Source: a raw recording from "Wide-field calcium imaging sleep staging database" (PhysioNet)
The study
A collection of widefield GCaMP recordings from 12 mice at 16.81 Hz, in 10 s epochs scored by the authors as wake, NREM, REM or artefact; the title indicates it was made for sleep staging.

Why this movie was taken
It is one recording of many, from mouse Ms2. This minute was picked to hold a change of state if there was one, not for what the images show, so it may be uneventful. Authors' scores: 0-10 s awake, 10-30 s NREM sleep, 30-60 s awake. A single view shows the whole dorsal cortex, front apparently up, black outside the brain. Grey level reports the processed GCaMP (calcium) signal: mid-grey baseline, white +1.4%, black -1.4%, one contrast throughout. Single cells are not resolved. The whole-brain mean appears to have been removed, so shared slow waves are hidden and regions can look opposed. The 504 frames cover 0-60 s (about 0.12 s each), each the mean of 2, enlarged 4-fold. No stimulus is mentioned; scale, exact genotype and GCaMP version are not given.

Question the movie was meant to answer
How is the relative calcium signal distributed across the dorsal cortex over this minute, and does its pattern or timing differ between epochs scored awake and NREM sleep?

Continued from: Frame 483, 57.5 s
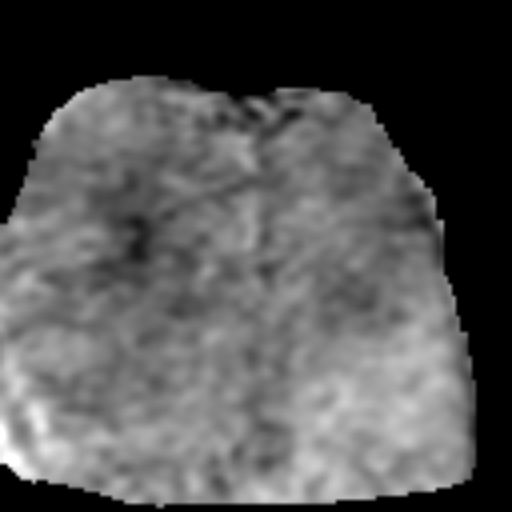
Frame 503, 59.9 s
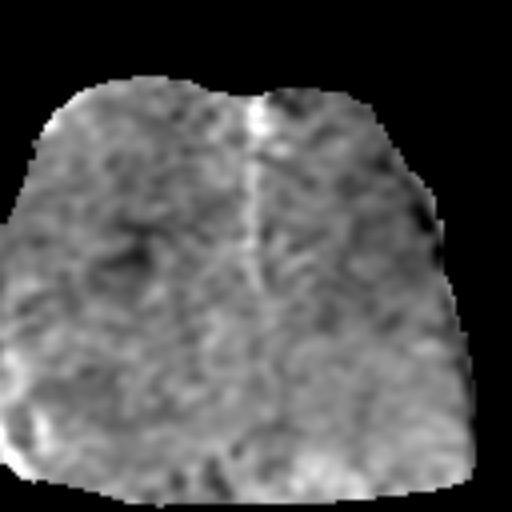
Sensorimotor cortex shifts its deepest low activity from one hemisphere to the other, still within awake scoring. The first side's deficit holds to 57.8 s, while visual cortex opposite is at its clearest, then lifts only in part. Lateral frontal-sensorimotor cortex of the other hemisphere darkens next, from about 58.3 s; by 58.7 s the deficit is concentrated in lateral somatosensory-parietal cortex, at nearly 1%, the same site as the deep cores near 25.5 and 45 s. It is only about half recovered by 59.5 s and still slightly low as the minute ends. Delayed callosal or thalamic influence could link the two sides, but independent local drops in firing fit equally well, and mean removal may add contrast. Raised visual activity fades gradually to a posterior-margin remnant.

A small dark spot persists at the suspected vessel, supporting a vascular part. The midline's bright-dark pairing from 58.3 s, with opposed lateral margins, suggests displacement, though the bright line outlasts its companion.

Across the minute, similar paired, one-sided and front-back patterns occurred in both scored states. What differed was duration: front-low, back-high phases lasted about five seconds twice in NREM, and no more than about three seconds awake. With only two such phases, and shared slow waves hidden, that is a hint rather than a marker.

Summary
Mouse dorsal cortex works as coupled regional networks: thalamic and callosal inputs engage matched areas of both hemispheres, and local circuits sustain or end their firing. GCaMP pools that activity, here relative to the cortical mean. One probable forelimb focus rose repeatedly, near 2 s, from 8.6 to about 11 s, near 29.6 s, at 37-40 s and at 46-48 s, usually with a weaker partner or none. The largest swings ran front to back. Under NREM scoring, frontal-sensorimotor cortex was low and visual-parietal cortex high at about 11.7-16.4 and 22.4-27.5 s, with both sensorimotor areas raised between, at 18-20 s. Sensorimotor cortex was lowest, on both sides, at 25.3-25.9 s. After waking was scored at 30 s, parietal cortex was modestly low, with breaks, until about 40 s. Sensorimotor cortex paired at 42-43 s and quietened on both sides at 44.1-45.5 s; from 52.5 s frontal activity gave way to sensorimotor activity, which collapsed by 55.7 s. Midline and margin signals probably mix blood and small movements.

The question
This movie answers the question partly. It shows the distribution: relative calcium shifts between frontal-motor, sensorimotor and visual-parietal cortex, over half a second to about five seconds, often in both hemispheres. The patterns were shared: paired sensorimotor rises appeared awake (42-43 s) and in NREM (18.7 s), as did bilateral sensorimotor deficits (45.0 and 25.5 s) and brief frontal dips (50.8 and 27.4 s). The timing differed: the front-low, back-high balance held for about five seconds twice in NREM and at most about three seconds awake, and was deeper in NREM. Other recordings in this collection overlap, however: the same mouse had awake phases of three seconds and NREM phases up to nearly seven, while another mouse had a deep four-second phase scored awake and none over two seconds in NREM. The difference is therefore suggestive and could not score sleep by itself. With only 20 s of NREM, no EEG and shared slow waves hidden, more cannot be said.

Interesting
First, the two long NREM phases were separated by a reversal, giving a front-back cycle of roughly ten seconds. In other work with the mean regressed, frontal and posterior GCaMP signals were strongly opposed in the delta band under ketamine-xylazine and less so awake (PMC5648115), but that is faster and under anaesthesia. Slow changes in arousal drive might set this cycle. Confidence is moderate for the timing, low for the cause; longer unsubtracted recordings with EEG and pupil would test it.

Second, sensorimotor deficits developed in both hemispheres and recovered together (22-27 s in NREM, 44.1-45.5 s awake), yet their darkest cores did not match, one lying further back. Many callosal connections link unlike areas (PMC10232863), so coupling need not be mirror-like, but vessels or movement could shape the cores. Confidence is low to moderate; electrodes in both areas would decide.

Third, the posterior midline fell by about 1% during and after one-sided sensorimotor rises near 9.5 and 47 s, recovering over several seconds, but not after those near 30 and 39 s. Venous blood drawn by activity, or a movement accompanying only some rises, could explain this. Confidence is low; reflectance imaging of haemoglobin with motion tracking would separate them.

